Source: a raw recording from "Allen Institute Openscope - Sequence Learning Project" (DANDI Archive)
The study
Awake, head-fixed mice on a running wheel passively watch three 2 s natural movie clips (A, B, C) while two-photon imaging covers four visual cortical areas at two depths each. It asks whether neurons come to predict a learned sequence.

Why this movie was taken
One recording of many, not chosen for its content. Mouse 688425 (female, 148 days; Cux2-CreERT2;Camk2a-tTA;Ai93) had two earlier training sessions. Here, 61 min in, clips and grey screen come in random order after 500 A-B-C repeats. Area LM, 275 µm deep. GCaMP6f in upper-layer excitatory neurons brightens when a cell fires. Left: fluorescence; right: dF/F against each pixel's median in this clip, black 0% to white +44%. About 0.42 s per frame (4 raw frames averaged), 0-59.32 s; 1.19 µm per pixel. Stimuli change every 2 s from 0.8 s; grey starts at 10.8, 24.8, 26.8, 28.8, 34.8, 42.8, 52.8 and 54.8 s. Running averages 3-20 cm/s per 3 s bin, lowest at 6-12 s. Motion-corrected by the authors; bleaching uncorrected. Flickering speckle is noise; smoothing and averaging hide fast or faint events. The authors' cell segmentation failed here. The view may be rotated or mirrored.

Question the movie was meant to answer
Which cells, if any, change brightness, when, and is there any relation to stimuli or running?

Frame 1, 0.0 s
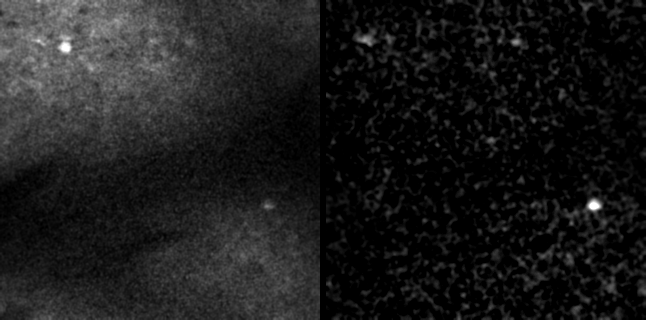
This is layer 2/3 of the lateral visual area LM in an awake mouse, where excitatory pyramidal neurons receive input from V1, other visual areas and local partners. When such a cell spikes, calcium enters and GCaMP6f brightens within tens to hundreds of milliseconds, then dims over roughly a second, so brightness is a delayed readout of firing. Locomotion and arousal are known to change visual cortical gain. After 500 ordered A-B-C repeats, random clips and grey test whether responses follow the image, the learned order or behaviour.

Most of the population is quiet or below detection now. One compact, soma-sized source beside the dark band is well above its own median, so that neuron has probably just fired, although it is dim in raw fluorescence. Conversely, the brightest cell, in the better-lit tissue across the band, barely stands out in dF/F: it sits near its usual level, perhaps from strong expression or chronically high calcium. A weaker, irregular rise beside it could be a cell or neuropil, the mesh of dendrites and axons. The oblique dark band is probably the shadow of a surface vessel, which would hide activity beneath it. One frame, before the first listed stimulus change, cannot link this firing to a clip or running.

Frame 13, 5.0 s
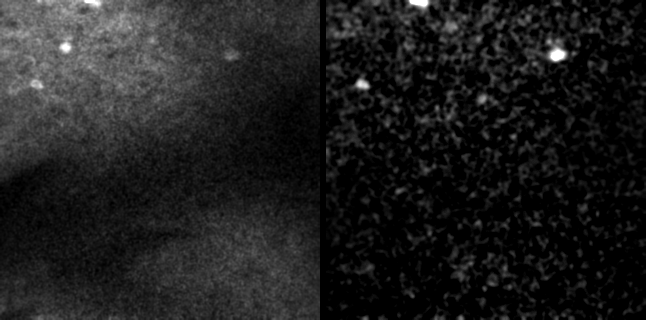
Layer 2/3 is firing sparsely, with activity passing between different neurons rather than rising across the population. The soma beside the dark band falls nearly to baseline by 0.8 s, as expected when calcium is cleared after a brief spike or burst. New transients then appear mainly in the better-lit tissue: a source at the field edge at 1.7 s, a neuron near the persistently bright cell at 2.1 s, and a third at 2.5 s that fades and brightens again by 3.8 s, so it probably fired twice. At 4.2 s, 1.4 s into a showing of clip C, a soma at the far side of the tissue lights together with another cell. Both are gone by 5.0 s, when three others are bright, including one cut off by the field edge.

Such turnover could reflect narrow tuning to successive movie features. Two of the three cells bright at 5.0 s were already rising at 4.6 s, so their spikes may have begun before the 4.8 s clip change; only the third appears just after it, timed for a response to the new clip. Spontaneous or running-related firing remains possible. The persistently bright cell stays steady, supporting high baseline fluorescence. The quiet across the band may partly reflect poor optical access.

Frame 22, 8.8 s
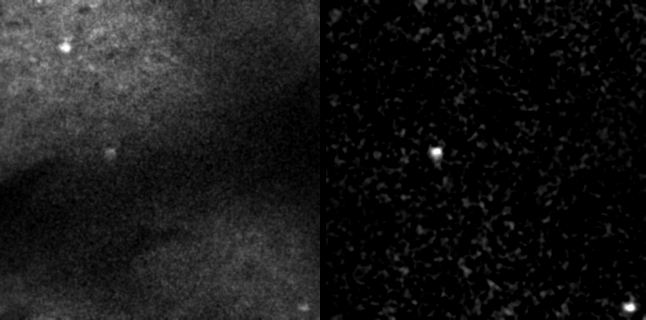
Neurons in layer 2/3 now differ in how long they stay active, and one fires at the same moment of a repeated clip. The soma at the far side of the better-lit tissue, active at 4.2 s, flashes again in the same place at 6.3 s. Those times are 1.4 and 1.5 s into two showings of clip C, so a late feature of that clip could drive it, though two events are few. It has mostly faded by 6.7 s, fitting a short burst. By contrast, two of the 5.0 s cells, one at the field edge and one where the better-lit tissue dims, stay bright to about 8.0 s. GCaMP6f would fade sooner after one burst, so both probably kept firing, spanning the change to clip B at 6.8 s.

A neuron beside the dark band rises modestly at 5.9-6.3 s, fades, then peaks at 8.4 s. A cell in the opposite, dimmer tissue also lights by 8.4 s, showing that poor optical access does not hide all activity there. Both precede the 8.8 s change, so they could follow later features of the clip or arise spontaneously. Diffuse signal in the better-lit tissue peaks at 7.2 s and is low by 8.8 s, all within a period of slow running, so running speed alone does not explain it.

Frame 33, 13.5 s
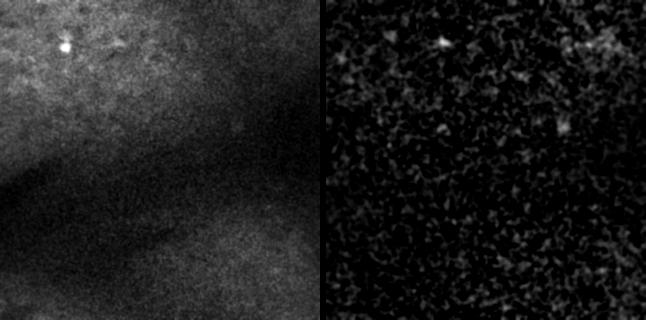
Removing the movie lowers the shared activity of layer 2/3 but does not silence it. About 0.5 s after clip C starts at 8.8 s, two neurons on the far side of the better-lit tissue brighten, timed for visual responses, then fade by 10.9 s. One of them is the cell that brightened just after the start of clip C at 5.0 s, so it may prefer an early feature of that clip. A cell cut off by the field edge in the dimmer tissue appears at 10.1 s and is gone by 11.4 s.

During grey the diffuse signal, probably the mesh of dendrites and axons, sinks on both sides of the band to its lowest so far at 11.8-12.2 s, as expected when visual drive is withdrawn. Yet one neuron rises at 11.4-11.8 s, and two others begin at 12.2 s and are intense by 12.6 s: one beside the persistently bright cell, the other with a fine process, probably a dendrite, also filling with calcium. Starting 1.4 s into grey, they cannot be responding to the 12.8 s change, so spontaneous, arousal-related or expectant firing is likelier. One is nearly at baseline by 13.5 s while the other is still fading, and diffuse signal is climbing again under the new clip, fitting returning visual input.

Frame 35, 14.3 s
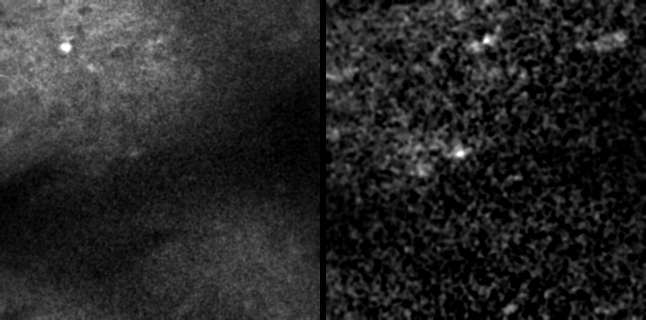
Diffuse activity in layer 2/3 climbs after the movie returns, while single neurons fire only briefly. The diffuse signal, low in grey, rises step by step from 13.0 s and is strongest at 14.3 s, 1.5 s into clip B, on both sides of the dark band. Shared neuropil input driven by the clip is the likeliest source, since the tissue texture stays the same and gives no sign that the plane has moved; running is also picking up from its slowest, so arousal could add to it.

The cell in the better-lit tissue that is still raised at 13.5 s is the one that burst late in grey, so it is clearing old calcium rather than answering the new clip. At 13.9 s another brightens weakly at the field edge as a ring, the shape expected when GCaMP6f fills the cytoplasm but not the nucleus, and fades by 14.3 s. Farther along the same side of the band, an irregular patch stays raised from 13.5 to 14.3 s, suggesting sustained activity in neuropil or an out-of-focus cell. At 14.3 s two compact sources, probably cells, light beside the band and on the far side, each with a weaker neighbour.

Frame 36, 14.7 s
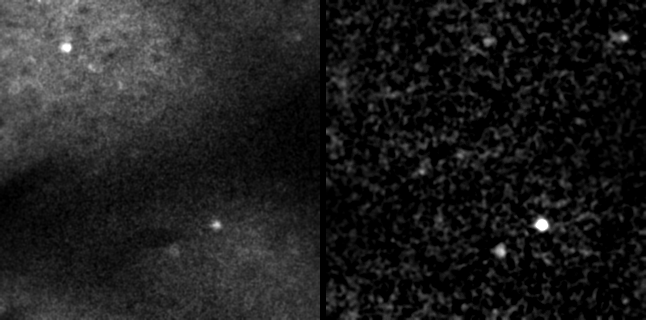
Firing shifts across the dark band: two neurons in the dimmer tissue light together within one frame, one strongly enough to stand out in raw fluorescence, the other more weakly. The stronger one probably fired a burst of spikes. They appear about 1.9 s into clip B, so a late movie feature, spontaneous activity or expectation of the next clip could drive them; even if averaging reaches the 14.8 s change, visual and calcium delays make a response to it unlikely.

Meanwhile the sources seen in the better-lit tissue at 14.3 s fade to weak remnants, and the diffuse signal falls by about half but stays above its grey level. The irregular patch farther along that side shrinks to a compact spot, which favours a cell within it. GCaMP6f can dim this quickly after brief firing, and the tissue texture is unchanged, so the fall more probably reflects less shared input than a change of focus. The new pair lights up while diffuse signal drops, so their firing is selective rather than part of a general rise.

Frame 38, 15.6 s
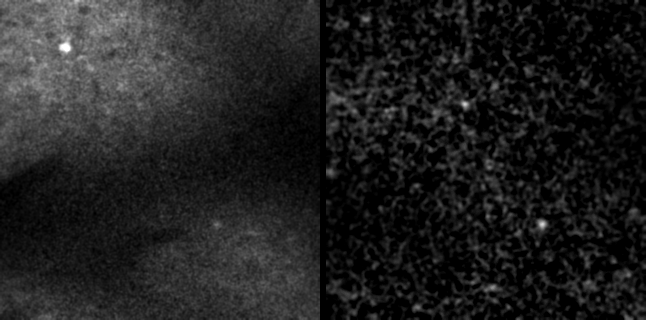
Calcium is clearing from the two neurons that fired together in the dimmer tissue, and clip A at 14.8 s recruits no comparably strong response. The stronger cell stays well above baseline at 15.1 s and is clearly dimmer, though still visible, by 15.6 s, a stepwise decay in one fixed place that fits GCaMP6f after a burst. Its weaker partner is gone by 15.1 s, as fewer spikes would explain.

A few faint sources appear at 15.1 s, about 0.3 s into the clip: a patch and an edge-cut source in the better-lit tissue, and two across the band. Most are weaker or lost by 15.6 s, so they may be small onset responses, though some barely exceed the noise. Diffuse signal also rises again on both sides of the band, well above its level in grey, so neuropil input driven by the movie is probable. A spot smaller than a soma at 15.6 s could be a process or noise.

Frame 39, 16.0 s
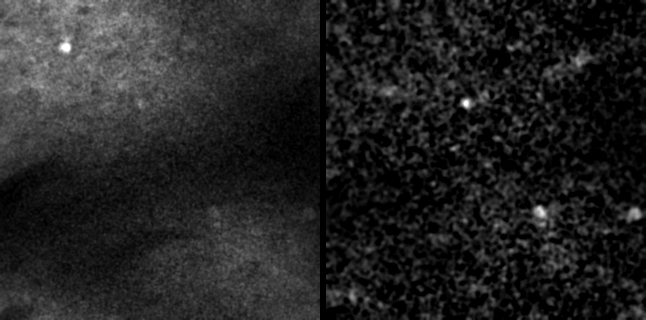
Layer 2/3 becomes more active about 1.2 s into this clip, with at least three sources brightening in one frame on both sides of the dark band. In the dimmer tissue, one neuron lights about a soma's width from the cell still fading at 15.6 s, while that cell falls almost to background. The source in the better-lit tissue hardly moves, so a sideways shift is unlikely and two neighbouring cells firing in turn fits better. A second cell brightens near the field edge, and both newly active cells are faintly visible in raw fluorescence.

The compact source in the better-lit tissue strengthens in the same place, making noise unlikely; it may be a process or the cap of a soma. Farther along that side, an irregular patch rises weakly, perhaps neuropil or an out-of-focus cell.

Diffuse signal rises with them on both sides of the band, so the single cells fire on top of shared input. A later feature of clip A could drive both, though running, which is speeding up over these seconds, or spontaneous firing remains possible.

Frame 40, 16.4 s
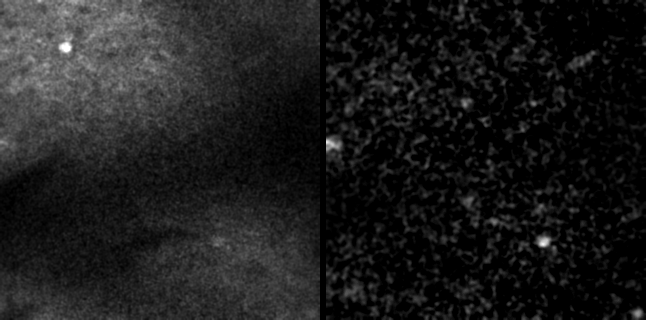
Activity in layer 2/3 passes to different neurons about 1.6 s into the clip, as the shared diffuse signal drops by about half. In the dimmer tissue, a new cell fires roughly two to three soma widths from the neuron active at 16.0 s, while that neuron and its partner near the field edge fall almost to background. The compact source in the better-lit tissue fades without moving, so these are separate cells rather than one displaced cell. Two more sources cut off by the field edge light up, one on each side of the band. The new cell and the edge source in the better-lit tissue also show in raw fluorescence.

Staggered responses to successive movie features would fit this turnover. Both earlier cells vanish within one frame, faster than the stepwise decay at 15.1-15.6 s, which a few spikes rather than a burst would explain; the tissue texture is unchanged, so there is no sign that they left the focal plane. The irregular patch persists weakly, perhaps as neuropil.

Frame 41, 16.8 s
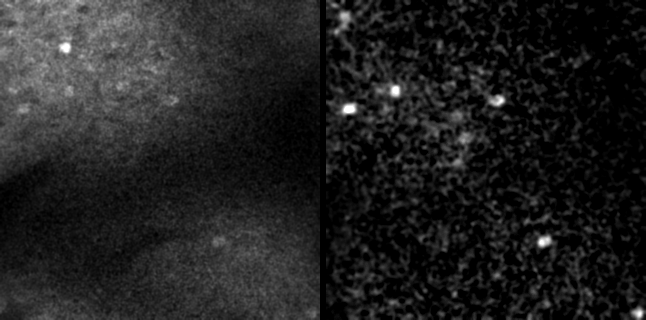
Layer 2/3 reaches its most synchronous firing of this clip at its very end, with three neurons in the better-lit tissue brightening strongly within one frame. Two are compact and one is a crescent, as when GCaMP6f fills cytoplasm around a dark nucleus; all three show in raw fluorescence, so they probably fired bursts. A weaker source lights near the field corner, with a faint strand beside it that may be a process. Diffuse signal in the better-lit tissue rises with them, so shared input probably increased too.

Across the band, the cell that appeared at 16.4 s stays bright and its edge-cut neighbour strengthens, suggesting continued firing. The edge source in the better-lit tissue and the irregular patch are lost. The persistently bright cell has not moved and the surrounding texture is unchanged, so the rise is neural rather than a change of plane.

Two neurons across the band also fired late in a clip, at 14.7 s. Because changes come every 2 s, expectation of timing is possible, but late movie features or arousal remain plausible. Clip A is about to be repeated, or has just restarted; a response to the 16.8 s change would have to be very quick.

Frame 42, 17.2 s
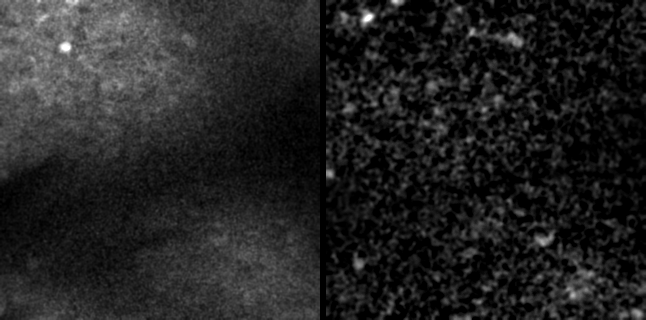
Synchronous firing ends quickly in layer 2/3, and weaker activity appears elsewhere about 0.4 s into the second showing of clip A. The three neurons that brightened together go nearly dark within one frame, leaving only faint traces in place. GCaMP6f can decay this fast after brief firing, and the tissue texture around them is unchanged, so short bursts that ended together fit better than a change of focus.

Near the field corner, a compact source, probably a neuron, lights beside the weaker remnant of the 16.8 s source, with another cut off by the edge. A fainter patch, perhaps a soma with a process, rises farther along. Across the band, the cell active since 16.4 s dims to a crescent, as expected if calcium is clearing from its cytoplasm, and diffuse signal rises, densest in one patch, probably neuropil. These rises are timed for onset responses, although spontaneous firing could also explain them.

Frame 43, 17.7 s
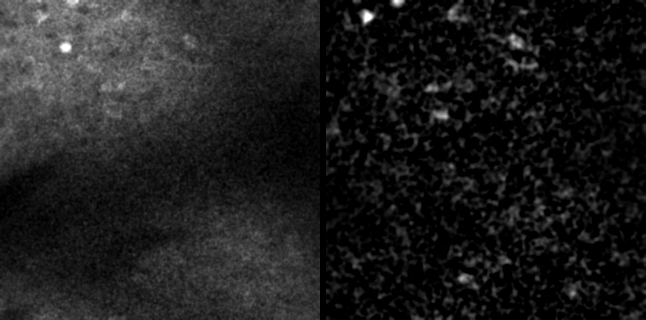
Firing is now sustained on one side of layer 2/3 and dies away on the other, about 0.9 s into the clip. Near the field corner, the compact neuron stays bright and its edge-cut neighbour strengthens. Their persistence in place points to continued firing, which supports a response to the new showing of clip A. The patch farther along becomes more compact and soma-like, with a short strand beside it that could be a process or another cell's rim.

Deeper in the better-lit tissue, two or three sources rise where only faint signal was present before. The tissue texture is stable and overall diffuse signal falls, so these are probably cells becoming weakly active rather than coming into focus.

Across the band, the crescent-shaped neuron is lost and the diffuse patch shrinks to a weak spot. Calcium clearance fits the crescent's stepwise fading since 16.8 s. One small new source there is probably a cell firing weakly.

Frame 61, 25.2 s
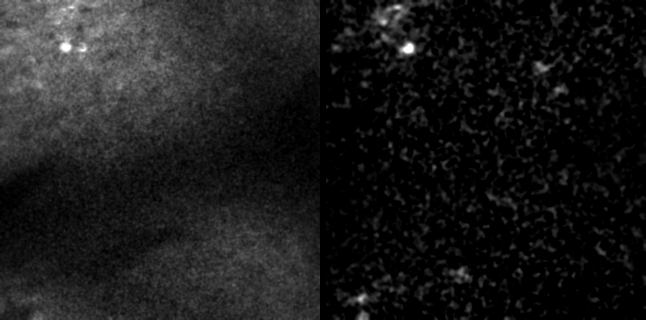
Layer 2/3 returns to sparse firing, and one neuron answers clip C for a third time. At 18.1 s, 1.3 s into clip A, several cells light on both sides of the band; they fade over the next second, and the pair near the field corner is dark by 18.9 s. Single neurons then take turns in the better-lit tissue: one fires strongly at 20.2-20.6 s, another nearer the band at 21.5 s, and one near it at 22.7 s, when an edge-cut cell also rises. Between these, at 22.3 s, the far soma that fired at 4.2 and 6.3 s fires intensely in the same place. All three events come 1.4-1.5 s into clip C, so a late feature of that clip probably drives it, although it missed the showing at 8.8 s. By 24.4 s little is active.

At 25.2 s, about 0.4 s into grey, a neuron beside the persistently bright cell lights intensely, its crescent visible in raw fluorescence. Weaker sources join near the same field edge and across the band. Clip offset could drive this. It is not the cell that burst beside the bright cell late in the earlier grey, which lies about 25 µm away and is only weakly raised now.

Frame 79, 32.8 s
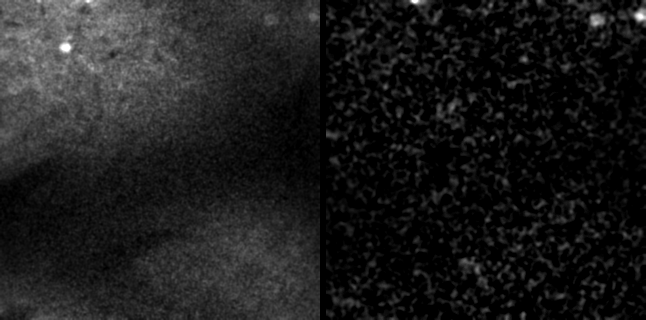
Layer 2/3 falls to its quietest during the long grey period, and its diffuse signal returns only when the movies do. All the cells active at 25.2 s are dark by 26.5 s, fitting brief firing around clip offset. The diffuse signal drops within a second of grey onset and stays low on both sides of the band to 30.7 s, although the mouse keeps running. It also fell in the earlier grey, so lost visual drive to neuropil is the likeliest cause.

Single neurons can still fire without an image. At 29.9-30.7 s an irregular source lights near the field edge beside the dark band, with a strand that may be a dendrite; it lies where the irregular patch rose at 13.5-14.3 s during a clip. Spontaneous, arousal-related or expectant firing could explain it here. It is a remnant by 31.6 s.

Diffuse signal climbs from 31.1 s, 0.3 s into clip C, first in the dimmer tissue. A separate neuron close by is weak at 31.6 s and stronger at 32.8 s. One edge-cut cell beside it is already bright at 32.4 s, late in the clip; another, the edge cell active at 4.6 and 22.7 s, joins at 32.8 s, again near the end of clip C.

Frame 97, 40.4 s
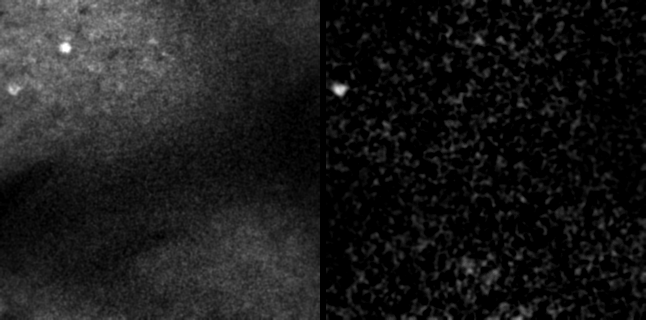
Layer 2/3 now shows the same neurons firing again, and for one the link to a clip is clear. The far soma fires with a short process at 34.1-34.9 s and again at 40.4 s. With its earlier events, it has answered five of seven completed showings of clip C, each beginning 1.3-1.6 s after onset, and no other clip or grey. A late feature of clip C almost certainly drives it, with response failures on some trials. Precisely timed, sparse responses of variable strength are typical of movie-driven layer 2/3 neurons in V1 [PMC8397750].

The neuron that was modestly bright at 32.8 s returns far brighter at 34.9-35.3 s. It starts about 0.1 s into grey, so its spikes may have begun at the end of the clip. Diffuse signal falls through this grey and rises sharply, most in the dimmer tissue, at 37.0-37.4 s when clip B begins.

A neuron fires late in grey at 35.8-36.6 s and again at 39.5 s in a clip, so one visual trigger cannot easily explain both. A cell on the far side glimmers at 36.6 s, then fires strongly at 37.0-37.4 s, timed for a visual response. At 38.3 s, 1.5 s into clip B, the neuron near the persistently bright cell that fired at 2.1 s in clip B fires intensely.

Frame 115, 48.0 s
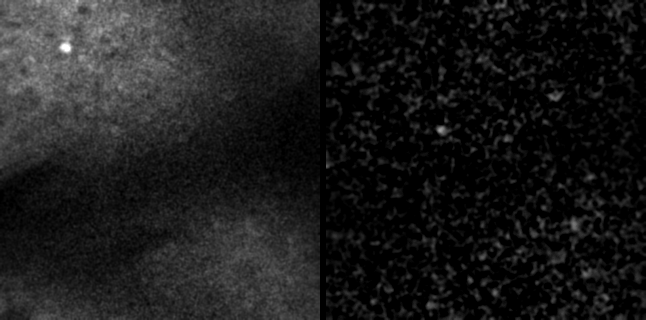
Layer 2/3 keeps passing activity between a few strongly firing neurons, some of it spanning the switch from movie to grey. At 41.2 s, 0.4 s into clip B, a neuron at the edge of the dark band fires, and one in the dimmer tissue joins at 41.7 s. At 42.1-42.5 s, late in the clip, a cluster around the persistently bright cell lights, including the neuron that fired late in clip B at 2.1 and 38.3 s. The band-edge neuron dims and then fires again by 42.9 s, when a cell beside the persistently bright one is intense. Both remain as faint traces at 44.2 s, as expected while calcium clears.

The intense cell is the one that fired at 25.2 s. Here it is already bright 0.1 s after grey begins, so its spikes probably started during the clip; this weakens a clip-offset explanation. Diffuse signal falls within 0.5 s of grey, stays low to 44.6 s, and jumps at 45.0 s as clip A begins.

A neuron in the dimmer tissue also fires at 45.0 s, 0.2 s into clip A. A streak across the band, probably a dendrite joining a soma, fills from 45.9 s, and another neuron flares in the better-lit tissue at 46.7-47.1 s. By 48.0 s only weak sources remain.

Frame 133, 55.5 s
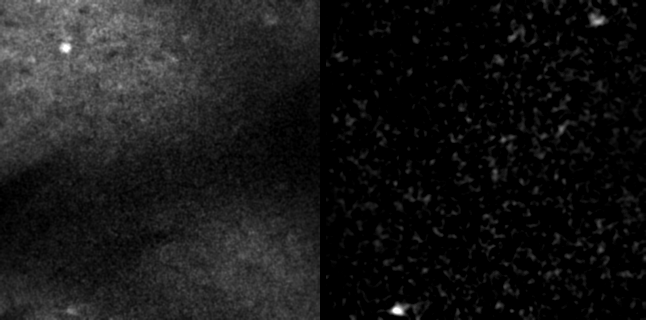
Layer 2/3 fires strongly in the last clip before grey, and some neurons continue into the blank screen while the shared signal drops. One cell fires late in clip B at 48.4-48.8 s, the population is nearly silent at 49.2 s, and diffuse signal then rises from 49.6 to 50.5 s, when a neuron and an edge-cut cell light. At 51.7 s, 0.9 s into clip C, a soma on the better-lit side fires intensely beside a second cell, a plausible visual response. At 52.2 s another neuron flares and the far soma brightens more weakly, 1.4 s into clip C, its usual moment.

At 53.0 s, 0.2 s into grey, the neuron that fired at 34.9 s shines with an edge-cut cell; both also fired around the end of earlier showings of clip C, so their spikes may begin late in it. The neuron is intense to 54.7 s and much weaker by 55.5 s, so it probably kept firing without an image. The 51.7 s soma, lost at 53.0 s, fires again at 53.4 s with another neuron, 0.6 s into grey.

Diffuse signal nevertheless falls by 53.4 s and stays low, as in all four earlier grey periods, fitting reduced visual drive. From 54.7 s a neuron across the band fires with a short process, probably spontaneously or through internal state.

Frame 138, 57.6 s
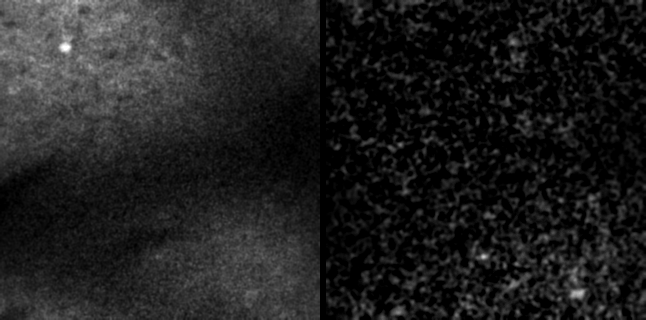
Layer 2/3 shifts from one neuron's sustained firing in grey to weaker, broader activity as a movie returns. The neuron across the dark band, lit with its process since 54.7 s, stays bright in place through 56.8 s, is a remnant by 57.2 s and nearly gone by 57.6 s. A plateau of about 2 s followed by this fast decay means it probably kept firing without an image, then stopped near the 56.8 s change. The new input may have suppressed it, or its burst simply ended. The weak remnant of the neuron that fired from 53.0 s fades from 55.5 to 56.4 s, fitting calcium clearing.

At 57.2-57.6 s, within 0.8 s of the start of clip B, diffuse signal rises, most clearly in the dimmer tissue, with two compact sources there: one soma-sized, the other smaller, perhaps a process. Diffuse signal has now fallen in every grey period and recovered after each return to a movie, with unchanged tissue texture, so visual input reaching neuropil is the likeliest cause.

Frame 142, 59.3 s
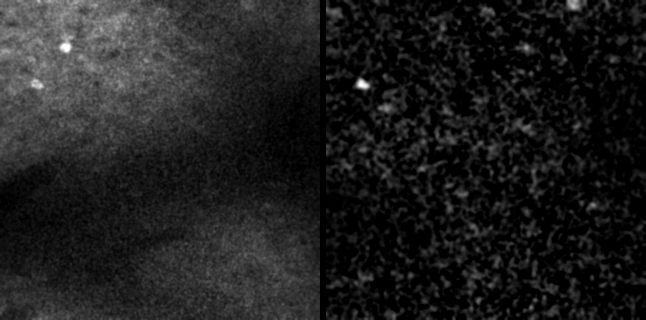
Firing in layer 2/3 again passes between neurons during the movies, several of them returning at a familiar moment of a clip. At 58.1 s, 1.3 s into clip B, the neuron beside the band that was bright at 0.0 s, 1.2 s into an earlier showing of clip B, fires strongly. It fades in place by 59.3 s, fitting calcium clearing. Two cells near the persistently bright one also light; the one that persists to 58.5 s fired late in clip B at 2.1, 38.3 and 42.1 s.

At 59.3 s, 0.5 s into clip C, the far soma's neighbour fires intensely, as it did early in clip C at 5.0 and 9.3 s. An edge-cut cell and a weak neighbour were already lit at 58.9 s, too early for a likely response. The diffuse rise of 57.6 s fell by 58.5 s while the clip continued, so the visual drive to neuropil may be strongest early in the clip.

Overall, firing is sparse and changing but not unrelated to the stimuli. Diffuse fluorescence averages about 2.5% lower in grey, and the far soma answered six of eight completed showings of clip C at 1.3-1.6 s, never clip A, clip B or grey. Other cells' preferences are only suggestive, no link to coarse running speed is visible, and learned prediction cannot be judged here.

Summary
Pyramidal neurons in layer 2/3 of LM combine visual, local and behavioural-state inputs. When they spike, calcium entry brightens GCaMP6f, which dims over about a second. Here firing was sparse and kept moving between neurons, but two regularities stand out. First, the diffuse signal, probably neuropil, fell in all five grey periods within about a second and rose again each time a movie returned; fluorescence averaged about 2.5% lower in grey. Second, one soma at the far side of the better-lit tissue fired at 4.2, 6.3, 22.3, 34.1-34.9, 40.4 and, more weakly, 52.2 s, always starting 1.3-1.6 s into clip C. Other bursts were less regular: two neurons late in grey at 12.6 s, two across the dark band at 14.7 s, several at 16.8 s, and neurons active in grey at 53.0-54.7 and 54.7-56.8 s. The tissue texture stayed stable and in register, so focal shifts do not explain these events.

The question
Largely yes. Individual cells brighten at identifiable times, and there is a relation to stimuli. The grey drop is larger than expected when stimulus labels are shuffled, and it scales with tissue brightness, so stray screen light is not the cause. The far soma answered six of eight completed showings of clip C and no showing of A, B or grey; this survives correction for the many sites tested. Other cells are suggestive only: one near the persistently bright cell fired clearly in four of nine completed showings of clip B (2.1, 38.3, 42.1, 58.1 s), and one fired about 0.5 s into clip C at 5.0, 9.3 and 59.3 s. Some firing is not tied to an image, such as the bursts of 12.6 and 54.7 s in grey. No relation to running speed is visible, but it is known only in 3 s bins. Learned prediction is not testable here: there is no comparison with untrained responses, and the far soma's firing needs only the clip.

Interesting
1. One soma stays the brightest in raw fluorescence throughout, yet barely changes in dF/F. Strong expression, nuclear GCaMP or chronically raised calcium are possible. It saturates the display, so whether it is filled or ringed cannot be judged. I am confident it is steady, unsure why; median normalisation would hide constant firing. A z-stack, a calcium-independent marker and electrical recording would test this.

2. Some neurons remain active without an image while the diffuse signal is low: one at 53.0-54.7 s, another at 54.7-56.8 s. The first also fired around the end of earlier showings of clip C, so a lasting clip-evoked response or an offset response is possible; the second began late in grey, so recurrent activity or arousal is likelier. I am fairly confident of prolonged calcium, not of its cause. Many grey trials with pupil, running and spike recordings would help.

3. The diffuse signal follows movie versus grey more regularly than most somata do. In mouse V1, neuropil responses are also more reliable than those of neighbouring somata [PMC5519560]. Two recordings of this mouse hint that running matters: the drop was also seen in area PM while it ran, but not in LM six days earlier while it sat still. Confidence in the drop is high, in the role of running low. Grey trials with and without running in one session would test it.

